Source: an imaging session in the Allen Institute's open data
# A few degrees of eye position decide which cells in mouse visual cortex answer a picture

Thirty-seven minutes into a visual task, a mouse stopped working for water, and its primary visual cortex seemed to reorganise. Excitatory cells that had been answering a picture faded, and others took over the same picture. This looks like an effect of attention, of running, or of learning pictures that were new that day. Much of it has a plainer cause: the eye had moved. Over half of the responsive cells answered their picture mainly while the eye sat within a window a few degrees wide, and this mouse held its eye in one place when running and in another when at rest.

The mouse itself seldom mistook an eye movement for a new picture. Its licks followed the pooled local response, but only relative to each picture's usual level.

## The circuit and the experiment

Excitatory neurons in layer 2/3 of primary visual cortex (V1) combine input from layer 4 with local and long-range signals, and send the result to higher visual areas. Each has a receptive field, a patch of retina in which a particular arrangement of light and dark excites it. When the eye turns, a different part of the scene falls on that patch.

In this Allen Institute session, 49 excitatory cells were imaged 175 micrometres deep in V1 of a 96-day-old female mouse. They carried the calcium indicator GCaMP6f, and responses are given as percentage rises in fluorescence. The recording also captured the neuropil, the mesh of axons and dendrites around the cells, which gives a pooled measure of local activity.

The mouse was head-fixed and free to run on a disc. A natural picture flashed for 250 ms every 750 ms, and she earned water by licking when it changed. She had trained on other pictures and was seeing these eight for the first time. Four percent of flashes were skipped. Grey screen came before and after the hour-long task, and a 30-second film was shown ten times at the end.

Eye position here means horizontal position, with zero at its usual place during working runs. The degrees rest on assumed eye and camera dimensions, and true angles could be up to about twice as large. All measurements come from this one session unless another study is named.

## 1. The eye moves with the legs

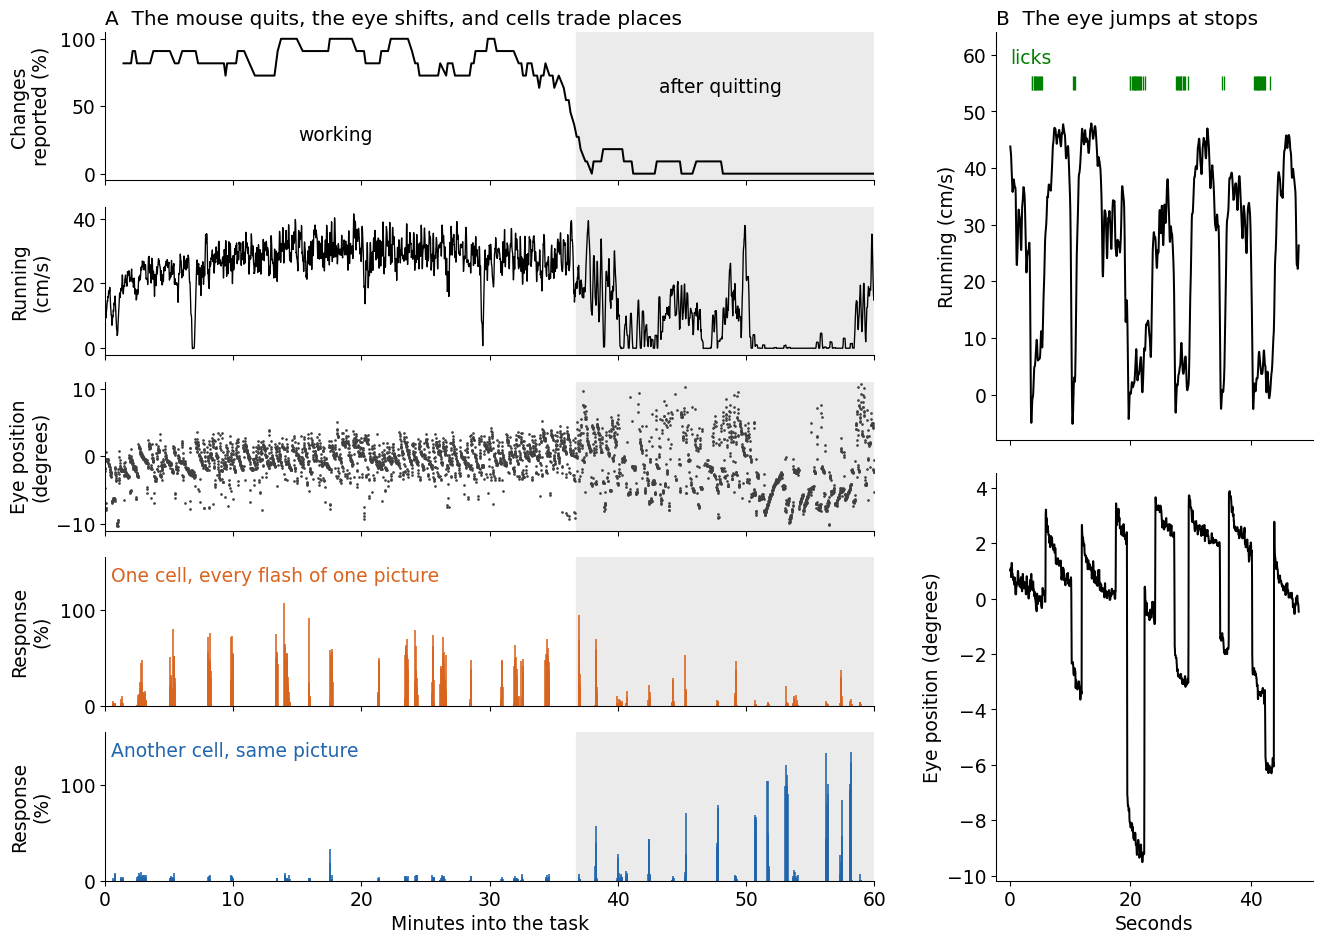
For 37 minutes the mouse performed well on the new pictures. She reported 134 of 159 changes (84%) and licked on none of 23 sham changes, although she often licked too soon. Then, having drunk 0.96 ml, she quit abruptly and reported only 4 of the remaining 127.

Quitting did not look like falling asleep. Her pupil was 8% wider than its mid-task diameter in the last 100 seconds of work, and 15% wider in the 100 seconds after. While she worked, the pupil was steady and nearly unrelated to running (correlation −0.12). Afterwards it swelled and shrank with each bout of running (0.58), and during a long rest near the end her eyelids narrowed by 14%. Satiety is the likely reason she stopped.

While working she ran 86% of the time, halting to lick. Her eye made about 11 saccades, or rapid jumps, per minute, with a median size of 4.7 degrees. These were tied to her stops and starts (panel B). Of the jumps in one direction, 85% came as she slowed, and of those in the other direction, 73% came as she sped up. After she quit, the eye settled at a median of −4.6 degrees when she sat still and +3.3 when she ran. It lay more than 4 degrees to the resting side on 5% of flashes before she quit and 40% afterwards.

In other work, spontaneous saccades in head-fixed mice accompany attempted head turns (Zahler and colleagues, eLife, 2021). A reasonable guess is that this mouse shifted her posture whenever she braked or set off, and the eye went along. Whatever the cause, running and resting gave her retina different views of the same screen.

## 2. The cells are selective and seem unreliable

The neuropil answered the flashes within about 100 ms, and its glow made 48 of the 49 cells appear responsive. With that glow removed, 25 cells were clearly driven by at least one picture, and in 18 of them no second picture gave even half the best response. Each of the eight pictures was the favourite of two to five cells. The better-driven cells reached half their peak about 160 ms after a picture appeared.

Even the favourite picture usually failed. The typical picture-driven cell gave a response clearly above noise on only 10% of its flashes, and an average flash evoked such a response in about one cell of the 49. Sparse responses to natural pictures are well known in mouse V1 (Yoshida and Ohki, Nature Communications, 2020), and probably arise because few pictures match a receptive field well enough to overcome local inhibition. Here, however, many of the failures were predictable.

## 3. Many cells answer through a narrow window of eye position

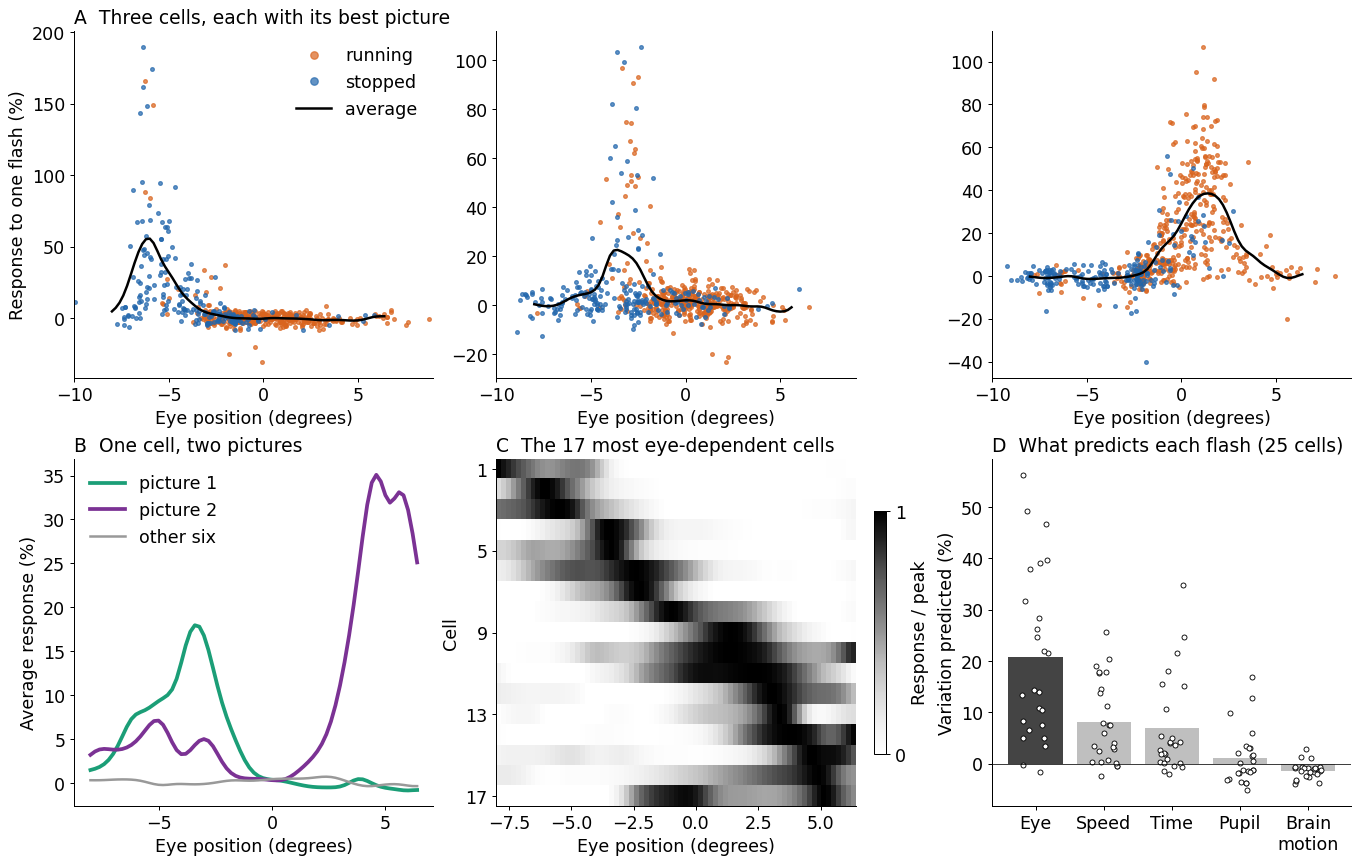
The cells in panel A respond strongly when the eye is in one place and hardly at all a few degrees away. Eye position predicted the response better than chance in 23 of the 25 picture-driven cells. With the eye within one degree of a cell's best position, the typical cell responded clearly on 42% of flashes. With the eye more than four degrees away, it responded on 1%. Both figures come from flashes that played no part in locating the best position.

In the 14 cells whose windows were well defined on both sides, the median width at half height was 3.8 degrees, with a range of 1.7 to 6.3. Several others outran the eye's range and may be wider. Different cells had different windows, which together covered the eye's whole range (panel C).

A single eye movement could switch a cell on or off between two flashes of the same picture. Among the 17 most eye-dependent cells, a movement towards the window raised the response from 15% to 85% of the cell's peak. A movement away cut it from 83% to 5%. The switch also happened when the mouse kept running throughout.

No rival explanation did as well (panel D). On average, eye position predicted 21% of the flash-to-flash variation in a cell's response to its best picture, and 56% in the best case. Running speed predicted 8%, time in the session 7%, pupil size 1% and sideways movement of the brain nothing. During fast running in the working period, eye position still predicted 14%, and speed nothing.

The cell in panel B points to the mechanism. It prefers one picture with the eye near −4 degrees and another with the eye near +5, and answers neither in between. Five cells had two such windows, for different pictures, more than five degrees apart. A signal that simply turned a cell up at one eye position would raise its responses to all pictures together, and so would a change of focus.

The likely explanation is that the eye slides each picture across the receptive field, and the cell fires when a suitable edge or patch lines up. A high firing threshold, together with an indicator that favours bursts, would narrow the window further. Receptive fields were not mapped, so this remains an inference. A recent preprint reaches a similar conclusion for the fovea of marmosets, where tiny eye movements account for much of V1's apparent noise (Ressmeyer and colleagues, bioRxiv, 2026). This session suggests that it also matters in an animal with coarse vision and no fovea.

## 4. A shift of the eye changes the population's code for a picture

Taken at face value, the circuit held two opposed classes of cell. Fourteen of the 25 responded at least twice as strongly during running, and eight at least twice as strongly at rest. Likewise, 11 lost more than half their response when the mouse quit, while five more than doubled theirs.

Much of this division followed from the windows. Cells with windows on the resting side tended to gain when the mouse quit, and those on the running side tended to lose (rank correlation 0.58). All the measured variables together predicted 27% of response variation. Leaving out running speed cost nothing, whereas leaving out horizontal eye position nearly halved the figure.

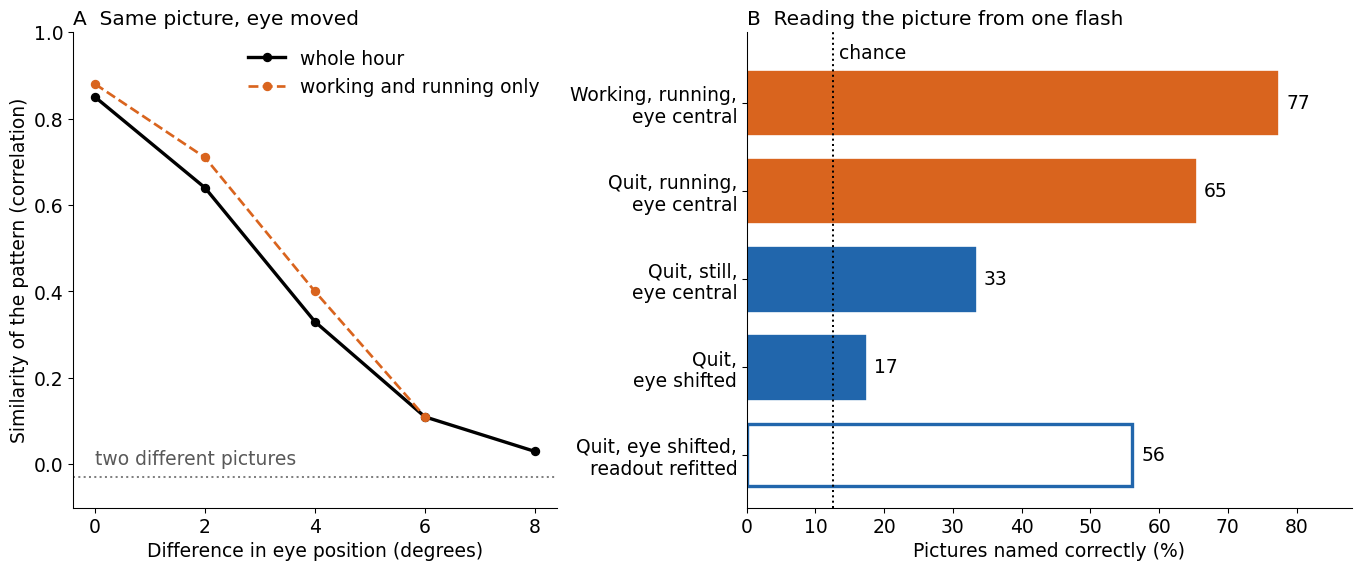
The pattern of activity across cells was highly repeatable as long as the eye was in the same place, with a correlation of 0.85 between averages of separate showings of a picture. That fell to 0.33 with the eye four degrees away and 0.11 at six degrees, close to the −0.03 between two different pictures. The decline was the same within the working, running period alone.

A simple readout of the 49 cells, fitted while the mouse worked and ran with her eye central, named the picture from a single flash 77% of the time, against 12.5% by chance. After she quit, it still scored 65% when she ran with her eye central. With the eye more than four degrees to the resting side, it scored 17%. The information had not vanished, since a readout fitted to that eye position scored 56%. Other cells were now carrying it.

Eye position does not explain everything. With the eye central but the mouse sitting still, the original readout scored only 33%. At matched eye positions, responses averaged about 1.45 times larger during running, although the cells varied widely (17 of 25 larger). That would fit the known boost that locomotion gives to V1 (Pakan and colleagues, eLife, 2016).

The fading cell in the first figure kept about 80% of its response at matched eye positions, but the late-rising cell needed more than a shift of the eye. On 20 early flashes with the eye already on the resting side it averaged only 3%, against 46% later. Its resting glow above the surrounding tissue also nearly tripled, so it may have drifted into focus. Brain state, a vertical eye shift of about two degrees and real plasticity could also contribute.

## 5. Licking tracks the relative size of the pooled response

If a saccade can rearrange the active cells almost as much as a new picture does, the mouse might be expected to mistake her own eye movements for changes. She seldom did.

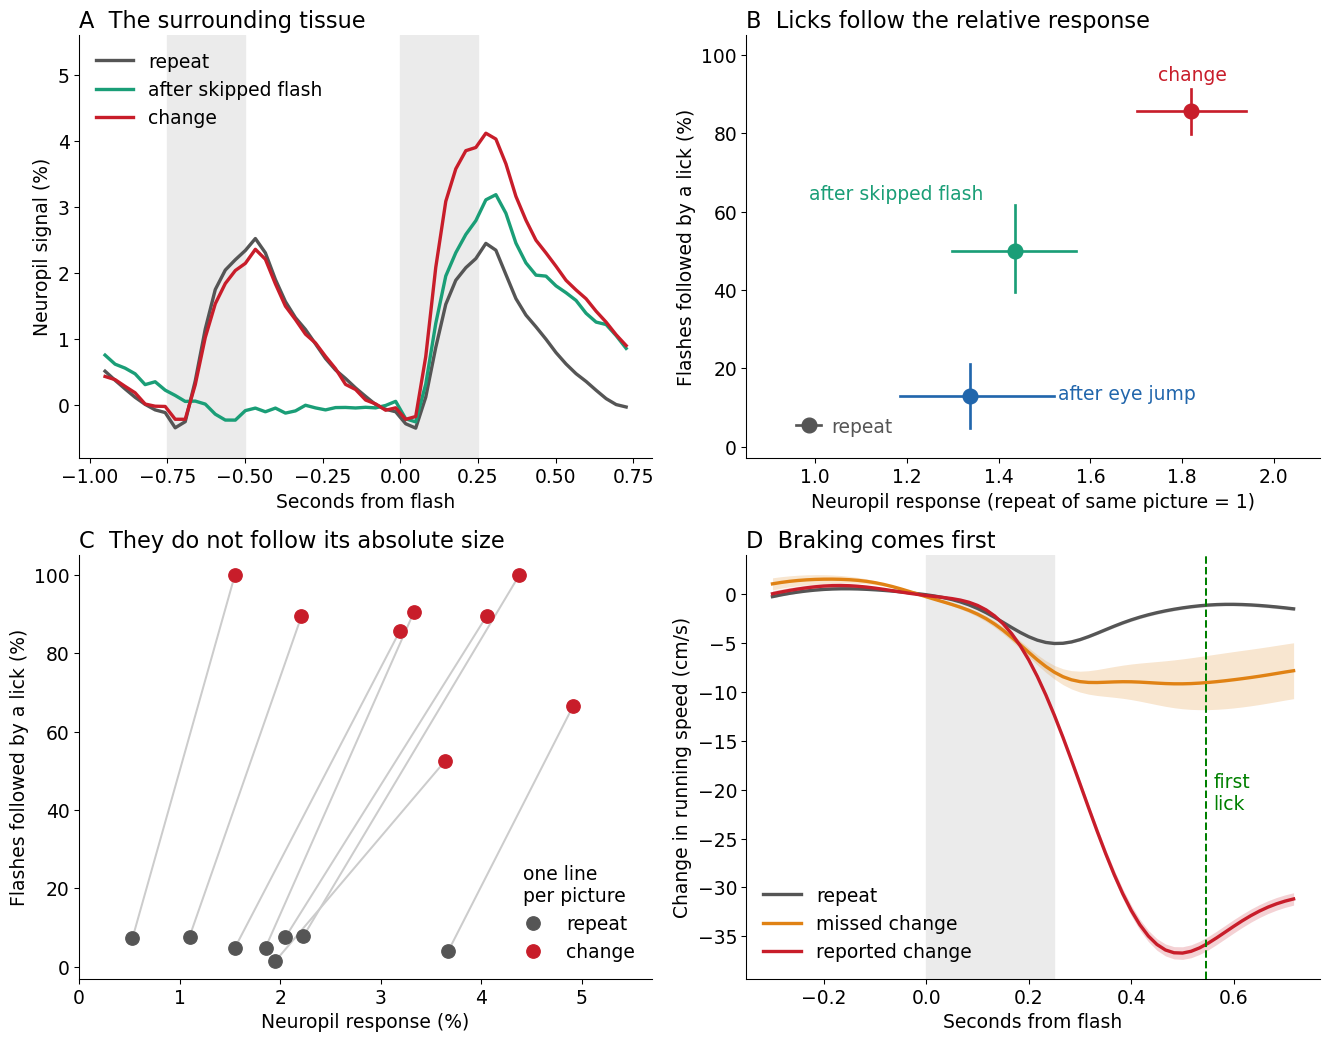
While she worked, a changed picture drove the neuropil 1.8 times as strongly as a repeat of the same picture (panel A; grey bands mark flash times). The cells showed no consistent preference, with only 14 of 25 favouring the change. A skipped flash excited neither the neuropil nor any cell detectably. But when the same picture returned after the gap, the neuropil responded 1.4 times as strongly as usual.

Her licks followed the same order (panel B). She licked after 5% of ordinary repeats, 49% of pictures returning after a gap, and about 85% of changes. She never licked during the gap itself, in 72 opportunities. After eye jumps of three degrees or more between flashes, the neuropil response was 1.3 times normal, nearly as large as after a gap, yet she licked after only 13%. Real changes always came at least three seconds after a lick. On those equal terms she licked after 7% of repeats, 69% of gaps and 21% of eye jumps (7 of 33, three of them during a stop already under way).

For a given picture, response size also separated her successes from her failures. The neuropil response was 1.95 times the repeat level on reported changes and 1.31 times on the two dozen misses. A difference was present 80 to 140 ms after the picture appeared (p = 0.01), before she began to brake hard.

Absolute size, however, was a poor guide (panel C). Repeats of the picture that drove this patch best raised the neuropil by 3.7% and drew licks 4% of the time. Changes to the weakest picture raised it by only 1.5%, and she reported all 21. Nor did size predict which flashes after a gap drew a lick. And after she quit, changes still drove the neuropil 1.55 times as strongly as repeats, yet she ignored them. No fixed threshold on this patch, which sees only part of each picture, can explain her licks.

The relative responses fit a published proposal that adaptation serves as the memory in this task (Hu and colleagues, PLoS Computational Biology, 2021). In that model, synapses carrying the repeated picture weaken, so a new picture, or a pause long enough for recovery, produces a larger response. My guess is that a small eye shift leaves most of the broadly tuned, adapted inputs in play, even as it pushes individual cells across their thresholds. A downstream circuit that summed over much of V1 would then be fairly tolerant of eye movements.

Novelty may have added to the pooled response early on. In the first five minutes, neuropil responses were 1.3 to 1.4 times their later working level, although the cells showed no such excess. New pictures are known to recruit more excitatory cells than familiar ones (Garrett and colleagues, eLife, 2020), but this session has no familiar pictures for comparison.

## 6. The decision reaches the legs long before the tongue

The first lick came a median of 546 ms after a change, but the mouse had begun to act much earlier (panel D). Running speed on reported changes parted from that on repeats at about 160 ms, and had halved by 290 ms. Missed changes began with similar braking, and the two separated only at 200 to 230 ms. On 38% of reported changes the eye also jumped, at a median of 250 ms. All 52 of these jumps preceded the lick, and 51 went towards the resting side.

She also checked her stride on ordinary repeats, slowing by about 4 cm/s from 37 and then recovering. On skipped flashes she slowed only gradually, by about 2 cm/s. Each flash therefore seems to start a stop, which is completed only if the evidence is strong enough.

The neuropil began to rise about 80 ms after a change, and spikes somewhat earlier. If V1 drives the decision to stop, roughly the first 150 ms of its response must do so. Activity that comes later, even well before the lick, belongs to an animal that is already stopping and whose eye may have moved.

## 7. Many silent cells lacked the right stimulus

Running alone did little to drive these neurons. During the opening five minutes of grey screen the mouse ran at 36 cm/s, yet 40 of the 49 cells produced no clear calcium transient. Two cells supplied 81% of all the transients. In the closing grey period, when she mostly sat still and the focus had probably shifted, 19 cells were silent.

One of the two active cells fired after saccades even on the blank screen, following 25 of 30 jumps in one direction and 8 of 23 in the other. The neuropil also responded to these saccades, about half as strongly as to a repeated picture. In other work, V1 receives a direction-specific, non-visual saccade signal from the pulvinar nucleus of the thalamus (Miura and Scanziani, Nature, 2022). That could be the source here, although movement of the screen's edges across the retina cannot be excluded. The other active cell ran opposite to the flashes, rising in the grey gaps and falling when a picture appeared.

Of the 24 cells that the pictures did not clearly drive, six responded reliably to the film. Four of them fired at the same moment in at least eight of its ten showings, and two averaged peaks above 100%. Three other cells answered a picture only when the eye was near an extreme of its range. At least nine of the 24 were thus visual neurons that the task had rarely suited.

## What to take from one mouse

This is one small field in one animal, and some of its fainter cells may be dendrites or partly out of focus. The tissue drifted sideways by about two cell widths over the session and probably in depth too, so slow changes are less certain than flash-to-flash ones. Nothing was manipulated, and the link between pooled response and licking is a correlation.

The firmest result is that these layer 2/3 cells were more precise than they first appeared. Many answered a particular picture at a particular position of the eye. Because the mouse's eye moved with her legs, that precision could pass for noise, for a preference for running, or for a change of engagement.

